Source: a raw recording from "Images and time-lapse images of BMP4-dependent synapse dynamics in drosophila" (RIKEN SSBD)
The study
The authors image cultured mouse neurons expressing BMP4-EGFP together with a vesicle marker, to follow where BMP4 sits and moves in axons. Companion recordings use the dense-core vesicle marker NPY-mCherry at about 2 frames per second.

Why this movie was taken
It pairs BMP4-EGFP (green) with synaptophysin-TagRFP-T (magenta), a marker of presynaptic vesicle clusters; overlap looks white. Neurites at 14 days in vitro, hippocampal by inference. The labels are inferred from file names and detector settings; the archive's title for this file names PSD-95-EGFP instead, apparently a mix-up. Laser-scanning confocal, 60x/1.4 objective, one image per channel per time point; a single merged panel, 106 x 106 µm, 0.132 µm per pixel. 62 frames, 1 min apart, 0 to 61 min (no stored time stamps), so faster movements between frames are not resolved. No stimulus or drug is recorded. Smoothed, fixed contrast, no drift or bleach correction. Mean brightness of both channels dips together from about 10 to 38 min in the raw data; the cause is not recorded (inferred to be focus drift).

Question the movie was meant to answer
Where does BMP4-EGFP lie relative to the presynaptic marker along neurites, and how do the positions and brightness of the two signals behave over an hour?

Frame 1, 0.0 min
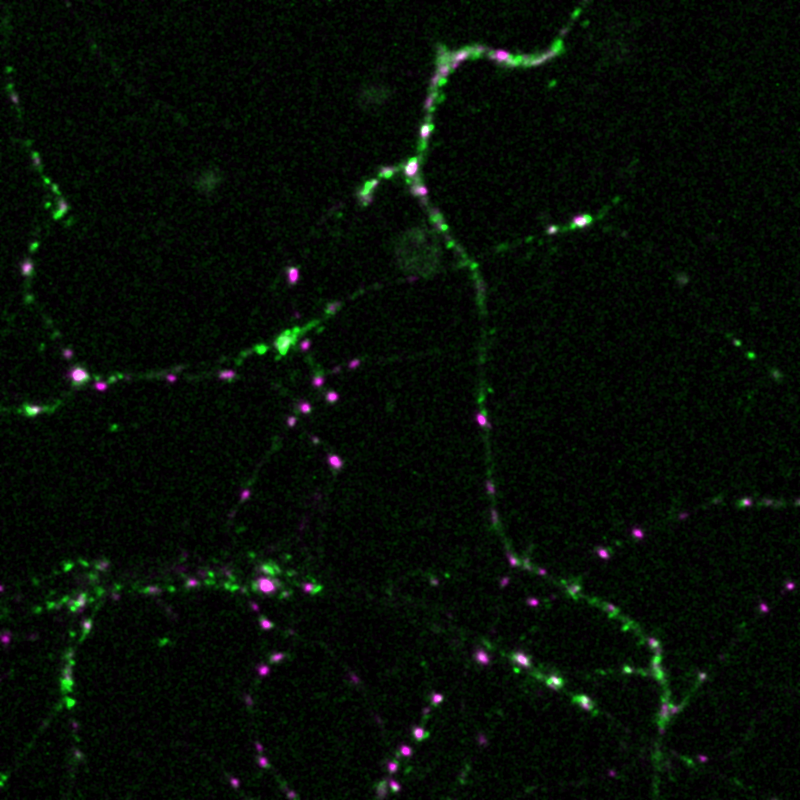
These are cultured mouse neurons, probably hippocampal, two weeks in vitro, when axons have normally formed many en passant boutons. In such axons synaptophysin is a membrane protein of small synaptic vesicles, so compact synaptophysin-TagRFP-T spots mark probable boutons. BMP4 is a secreted signalling protein. As secretory cargo it is typically packaged in the cell body, carried along microtubules by motors and released by exocytosis; the study's comparison with NPY suggests dense-core vesicles as its carriers. The experiment asks whether BMP4 resides at boutons and whether either pool moves, grows or fades over an hour. At one frame per minute it can follow lasting pools, but not the runs of individual vesicles.

At the start, BMP4 is spread among many small puncta strung along neurites, consistent with carriers both between and at boutons. Some synaptophysin clusters contain BMP4 or have it right beside them, as on the long branching neurite, while many beads on thin processes show little or none. Conversely, a large BMP4 accumulation on the left-hand neurite has little synaptophysin. The two cargoes therefore overlap only partly. BMP4-poor boutons may lack BMP4 or belong to axons expressing little of the fusion protein; a single frame cannot show which puncta are anchored.

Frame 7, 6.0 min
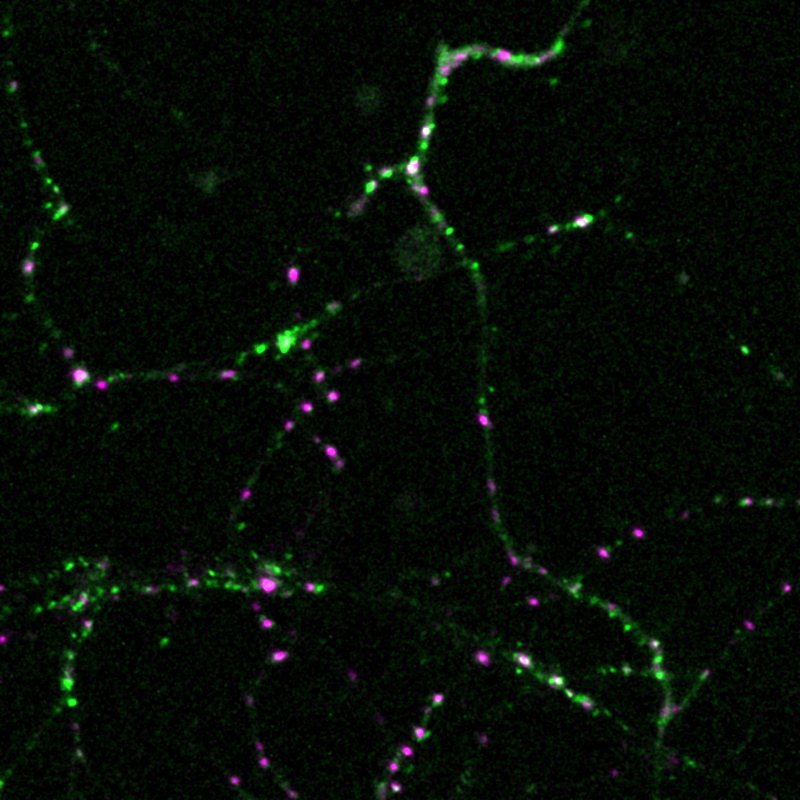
Most presynaptic clusters hold their positions over these six minutes, as expected of boutons whose vesicle pools are anchored, typically by synapsin and actin. The large BMP4 accumulation on the left-hand neurite also stays, so it is a lasting store rather than passing cargo.

A minority of synaptophysin pools are mobile. Below the lower-left bundle, two neighbouring clusters join into one within the first minute. Further up, a BMP4-poor cluster stretches, then separates into a bright part and a dimmer remainder, about 2 µm apart at 6 min. On the far right, another shifts about 3 µm, mostly in the last minute. Such sharing of vesicle packets between boutons is known in cultured hippocampal axons (PMC2908741); bending of the thin process could explain some shifts.

Small BMP4 puncta rearrange more: two on the right give way to one brighter spot, and a weak one on a BMP4-poor process brightens about twofold in the last minute. This fits mobile carriers, but their paths are unresolved, and disappearance need not mean secretion.

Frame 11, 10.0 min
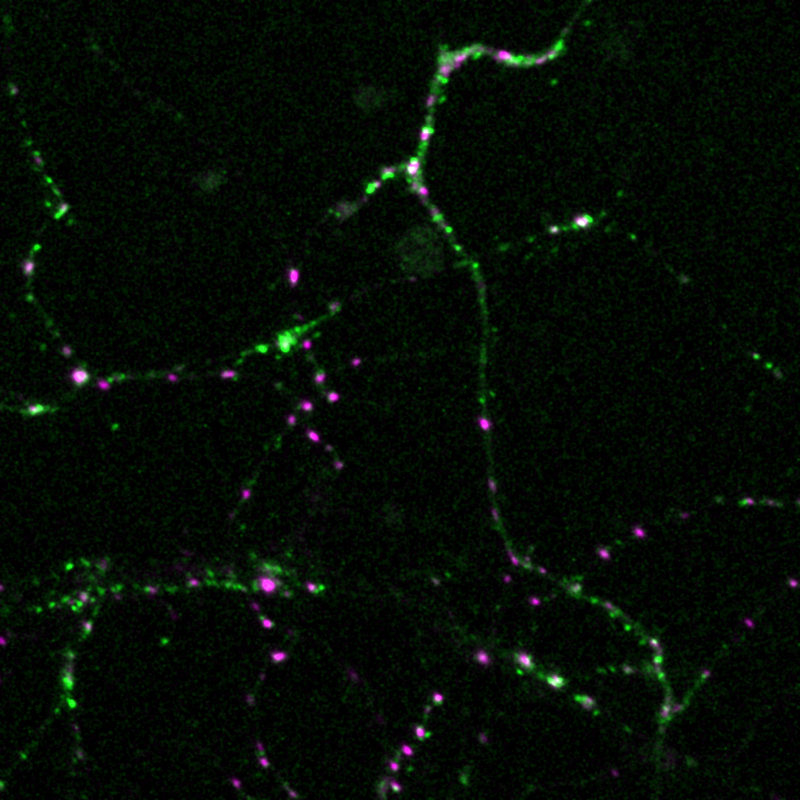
Most presynaptic vesicle pools stay anchored, but one moving synaptophysin packet now shows sustained, directed travel. It is the bright part that separated earlier from the BMP4-poor cluster below the left-hand BMP4 store. It moves another 3 µm away from its remainder, at about 1 µm per minute and then slowing almost to a stop by 10 min, where a smaller synaptophysin spot with some BMP4 had sat since the start. A coherent group of vesicles carried along the axon and captured at that existing site would explain this better than passive jitter. In other hippocampal axons, recycling vesicles move in bouts of about 1 µm that depend on actin more than on microtubules (PMC7578807), which may suit this slow pace. The dim remainder staying behind argues against bending of the whole process. The far-right cluster goes about 1 µm further by 8 min, then returns about as far.

At the right, the single BMP4 spot is replaced by two puncta, so the earlier apparent joining was probably carriers meeting and parting rather than fusing. The large BMP4 store persists.

The diffuse, faint swelling beyond the side branch's last bright puncta draws back by 8 min, then advances 2–3 µm by 10 min; it may be a motile tip. Slight dimming of weak BMP4 puncta may be focus, not secretion.

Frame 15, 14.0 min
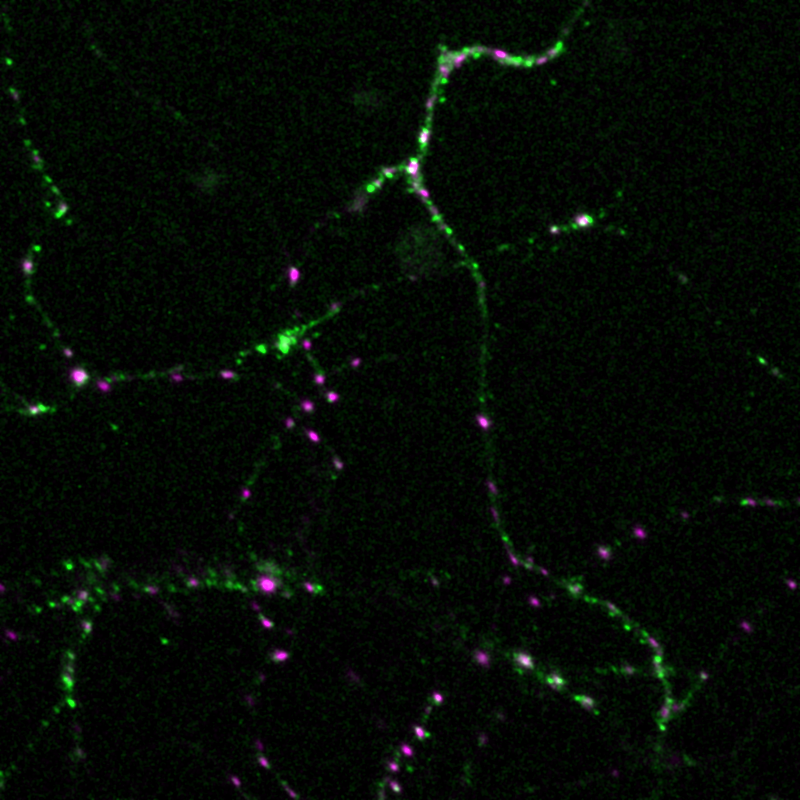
The presynaptic vesicle pools are mostly in a holding phase while BMP4 carriers keep turning over around them. The synaptophysin packet that travelled earlier now stays within about 0.5 µm, which supports recapture. A small mixed spot lying between it and its remainder at 10 min is gone at 11 min, as the remainder stretches toward it and then shows more BMP4, so some cargo has probably passed back. The far-right cluster creeps less than 1 µm, and the large BMP4 store keeps its place.

Along the long neurite, BMP4 puncta appear just beyond a bright synaptophysin cluster at 12 and 13 min and are gone by 14 min, while the cluster stays put. Another BMP4 punctum appears below the lower-right branch junction by 13 min and remains at 14 min. Carriers probably pass through or pause briefly at such sites, although one-minute sampling cannot link them into tracks.

The faint side-branch swelling wavers, then moves about 2 µm back toward the branch, undoing its earlier advance. Weak signal continues beyond it, so it is more likely a mobile swelling along the neurite than the tip I suggested. General dimming coincides with the suspected focus drift, so it is not evidence of BMP4 release.

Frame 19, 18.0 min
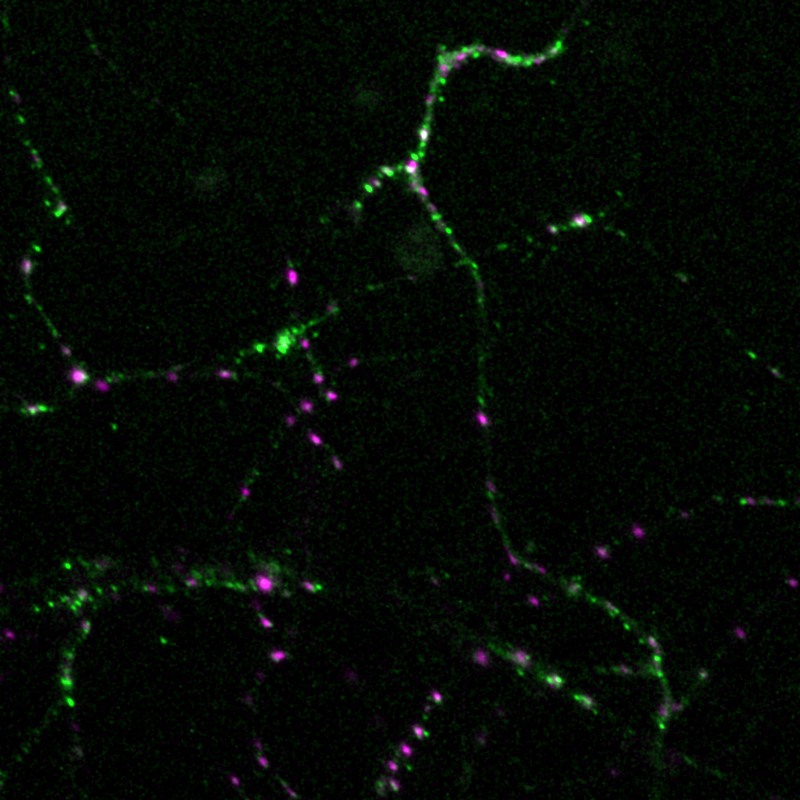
The neurons mainly hold their presynaptic vesicle pools in place while BMP4 cargo keeps redistributing. The synaptophysin packet that travelled earlier creeps only about half a micrometre, so its capture has now lasted some eight minutes. The far-right cluster drifts about another micrometre, which suggests a looser tether or a slowly moving process.

The clearest change is on the short side branch. Its diffuse swelling stretches outward along the neurite at 15 min and thins into a faint, beaded line by 17 min. At 18 min a distinct BMP4 punctum sits where the swelling had been. Probably loosely held membrane cargo spread out and a carrier paused there, though a change in the neurite's shape or focus could contribute.

At the far right, two BMP4 puncta draw together by 15 min, then lie about 4 µm apart from 16 min, again fitting carriers that meet and part. Along the long neurite, a small BMP4 punctum persists about 2 µm from the bright bouton without joining it. The large BMP4 store stays.

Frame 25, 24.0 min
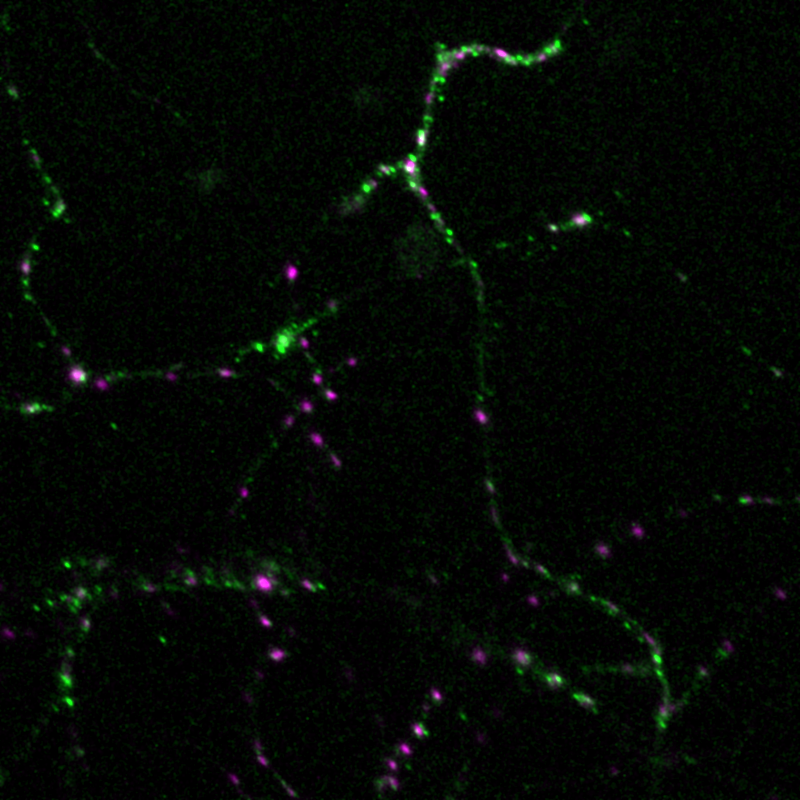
Most boutons keep their vesicle pools anchored, but two synaptophysin clusters at the far right now move the same way. Each shifts about 2 µm along the faint line leading to the lower-right branch junction, and their spacing is near 10 µm at both ends of the interval. They do not move in step, however: the outer one goes nearly 2 µm between 18 and 19 min, the inner one more than 2 µm between 19 and 20 min, and their spacing swings between about 8 and 11 µm. Two packets moving along one process, or a stretch of axon that gives and tightens, would explain this better than one rigid slide. A third cluster, closer to the junction on the same apparent line, stays put, so the field as a whole is not drifting.

On the side branch, the BMP4 punctum seen at 18 min is already gone at 19 min, and the diffuse swelling is back, alternately spreading and gathering. This fits a brief carrier pause in loosely held cargo.

The packet that travelled early remains captured, and the large BMP4 store persists. General dimming still coincides with the suspected focus drift, so fading puncta do not show secretion.

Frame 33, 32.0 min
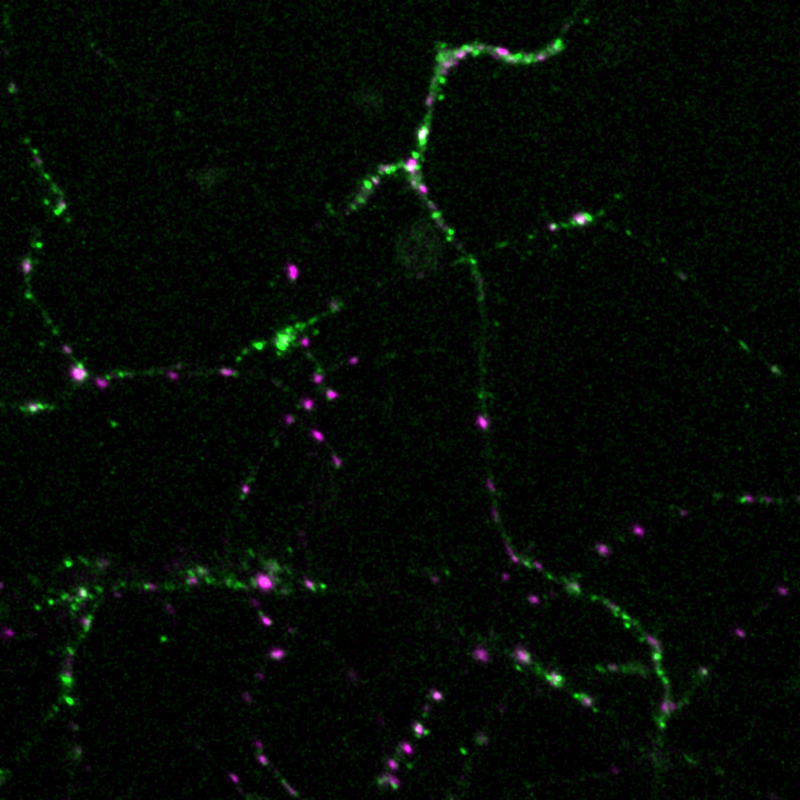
The boutons mostly keep their vesicle pools while BMP4 carriers visit and pass them. On the line to the far-right pair, a BMP4 punctum sits at 24–26 min just on the junction side of the inner synaptophysin cluster, lies about 2 µm beyond it at 27 min and another 2 µm along at 28 min, then is lost. A carrier that paused beside the cluster and ran past it fits best. The inner cluster itself shifts about 2 µm the same way by 28 min, while the outer one moves less than 0.5 µm, so their spacing shrinks from about 10 to 8 µm. This again favours independent packets or local slackening over rigid sliding.

Along the long neurite, the bright bouton slips just under 1 µm by 28 min, then holds. At the next cluster toward the lower-right branch, BMP4 that was absent at 23 min overlaps synaptophysin at 24 min and has halved by 25 min, while the synaptophysin remains. BMP4 can thus visit a bouton for a minute or so without its vesicle pool dispersing; departure and secretion look alike here. Low on the neurite below the large store, a BMP4-poor cluster begins to gain BMP4 at 31–32 min.

The side-branch swelling rounds up around 28 min and thins at 30 and 32 min, repeating its earlier cycle. The large store persists.

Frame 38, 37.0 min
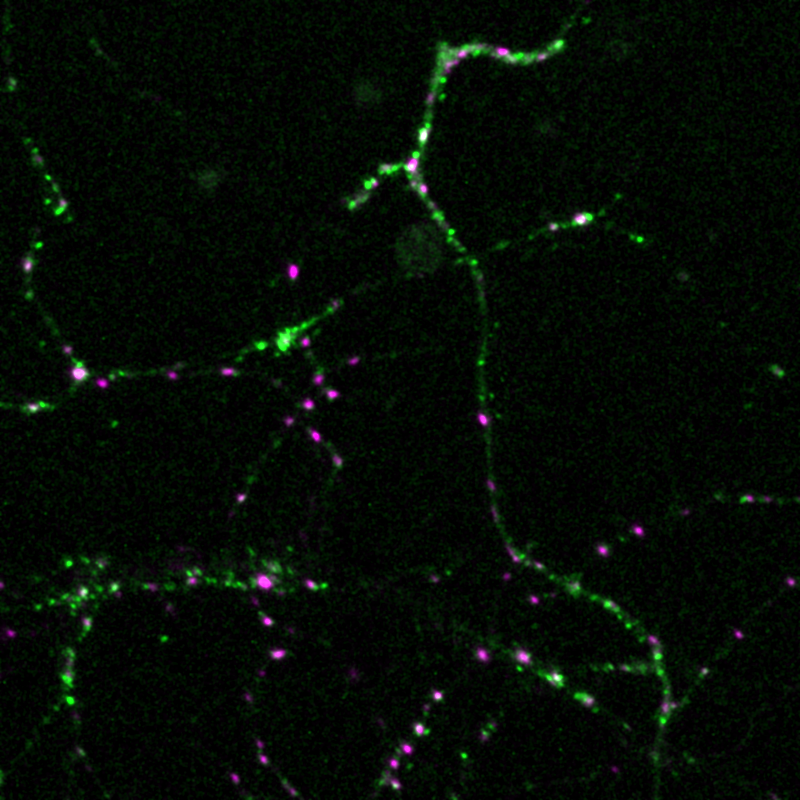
BMP4 carriers make their longest apparent moves so far and lodge at two sites, while most synaptophysin pools stay put. On the thin neurite at the far right, BMP4 arrives at 35 min at the outermost spot, which holds weak synaptophysin. A similar punctum then appears about 11 µm back toward the bright bouton at 36 min and another 14 µm along at 37 min. If this is one carrier, it averages roughly 0.2 µm/s, which fits motor-driven transport with pauses. Carriers in the study's faster companion recording can exceed 1 µm/s, so separate carriers remain possible. Some BMP4 stays beside the outermost spot.

The synaptophysin cluster low on the neurite below the large store, still until now, is several times richer in BMP4 by 33 min than even before the dimming. It then creeps about 1 µm further from the store with its BMP4, so the two cargoes may be moving as one packet, although sliding of the process is possible.

Of the far-right synaptophysin pair, the outer cluster moves about 1.5 µm outward while the inner holds, restoring their spacing to about 10 µm.

On the upper side branch, the swelling gathers at 33 min, sends faint material outward by 34 min and draws back into a compact body by 36 min. A BMP4 punctum sits at its visible end by 37 min. The large store persists.

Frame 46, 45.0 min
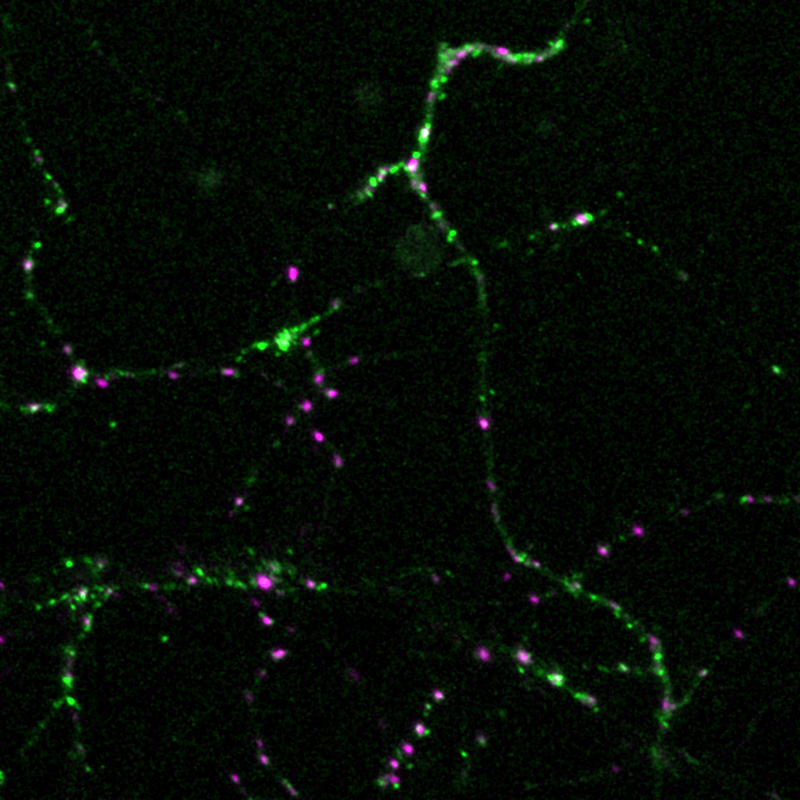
Most presynaptic pools have settled while BMP4 carriers keep travelling between them. Both far-right synaptophysin clusters show no net shift over these eight minutes, so their earlier moves were episodic. The long neurite's bright bouton slips only about half a micrometre, with small BMP4 puncta lingering just above it. The exception is the cluster low on the neurite below the large store, which carries its newly gained BMP4 another 1 µm away by 40 min and then wavers.

On the thin neurite between the large BMP4 store and the long neurite, a distinct BMP4 punctum appears by 40 min, lies about 2 µm closer to the store at 41 min, then gives way to weaker puncta. Another sat on the same apparent line, beyond the long neurite, at 38 min, and extra BMP4 lies at the crossing at 39 min. One carrier covering that gap would average about 0.13 µm/s, plausible for motor transport with pauses, but they may be separate. At the far right, the outermost spot keeps its extra BMP4, so that cargo is held.

On the side branch, the swelling re-forms and draws back about 4 µm by 42 min, then spreads again by 45 min. A faint spot stays 5–6 µm beyond it from about 40 min, so some cargo probably split off and was held. The large store persists.

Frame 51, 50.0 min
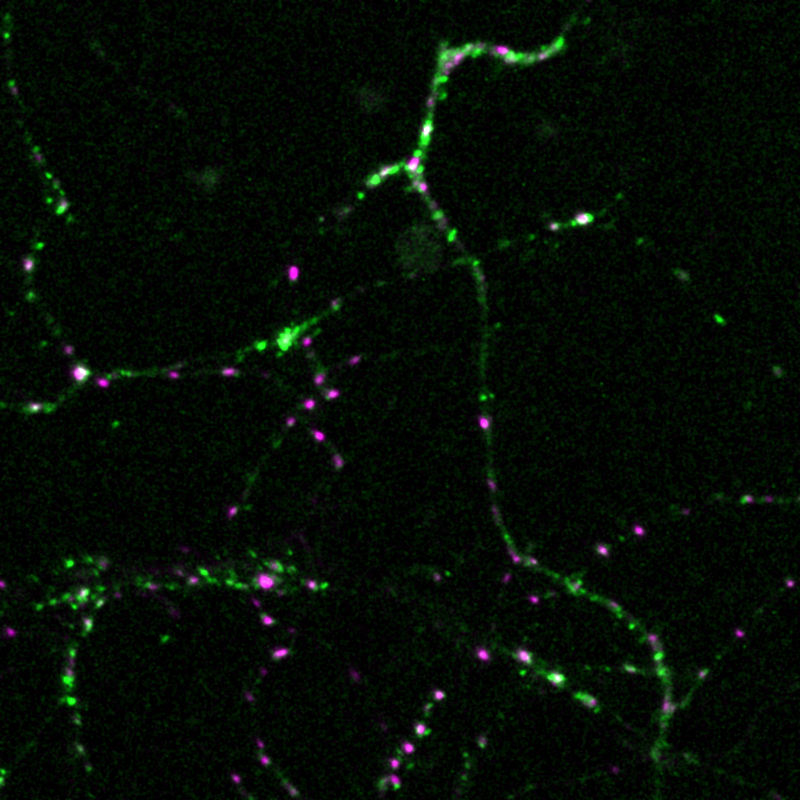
BMP4 carriers on the thin far-right neurite now stop for minutes at a few sites, and one seems to leave a place where BMP4 had been held. At 46 min a punctum appears about 8 µm from the outermost spot, back toward the bright bouton. It lies about 2 µm further by 48 min and stays there. The outermost spot keeps its extra BMP4 through 48 min and loses it by 49 min, when a punctum appears about 2 µm back along the neurite, itself gone at 50 min. The spot's weak synaptophysin persists. A carrier departing therefore explains the loss better than secretion, though one-minute sampling cannot exclude both.

Most synaptophysin pools hold, including the far-right pair, but the cluster low on the neurite below the large BMP4 store shifts about 2 µm between 46 and 47 min, then stops. Its BMP4 goes with it and is only somewhat weaker at 50 min, which supports the two cargoes moving as one packet or with one stretch of process. The long neurite's bright bouton overlaps more BMP4 at 49 min only, a brief visit.

The side-branch swelling gathers at 47 min, then moves outward about 5 µm by 50 min, leaving a BMP4 punctum behind it. The large store persists.

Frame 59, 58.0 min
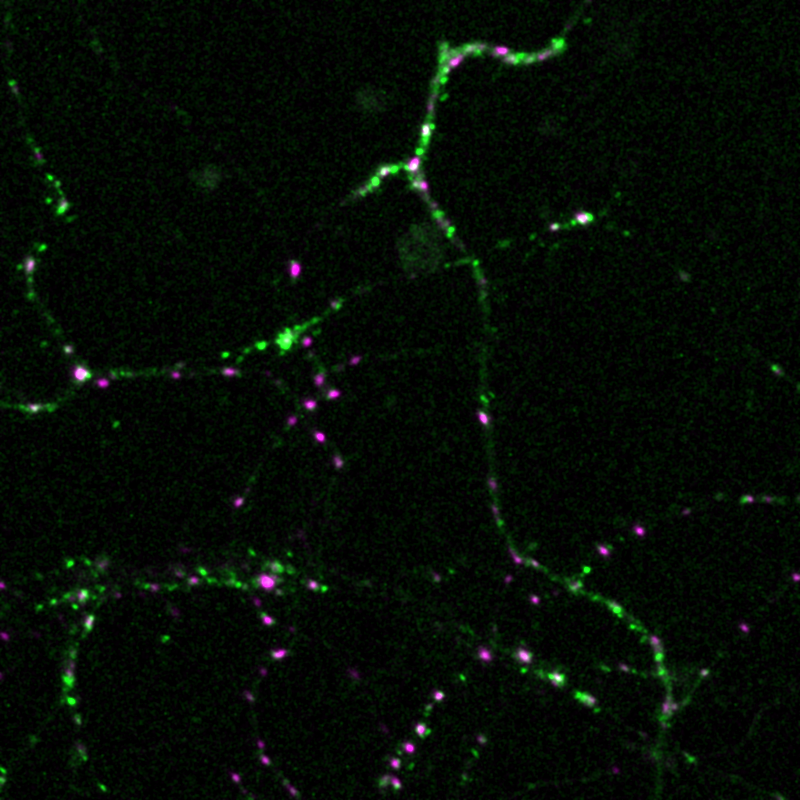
BMP4 carriers are again reaching new sites along neurites while most synaptic-vesicle pools hold. By 57 min a bright BMP4 punctum sits on a thin offshoot, between the long neurite and a synaptophysin-rich bouton, and stays there at 58 min, so a carrier has probably paused short of the bouton. On the long neurite, an unusually bright BMP4 spot at 57 min is replaced a minute later by one about 3 µm closer to that offshoot, fitting a moving carrier or a small group of them. The bright bouton higher up overlaps BMP4 more by 57–58 min, consistent with local arrival.

On the thin far-right neurite, the farther stopped punctum leaves its site by 51 min, lies about 3 µm back toward the outermost spot until 54 min, and is gone at 55 min. A second punctum waits about 2 µm from the outermost spot at 51–54 min and is about 1 µm closer at 55 min; from 56 min that spot again holds about twice as much BMP4. Capture there is thus reversible.

The far-right synaptophysin pair becomes mobile again: the inner cluster backs up over 1 µm by 53 min, then moves about 2 µm outward, while the outer moves less. The cluster low on the neurite below the store steps 1.5 µm back toward it between 55 and 56 min, still with BMP4. The side-branch swelling tapers into a thin line by 58 min, and the large store persists.

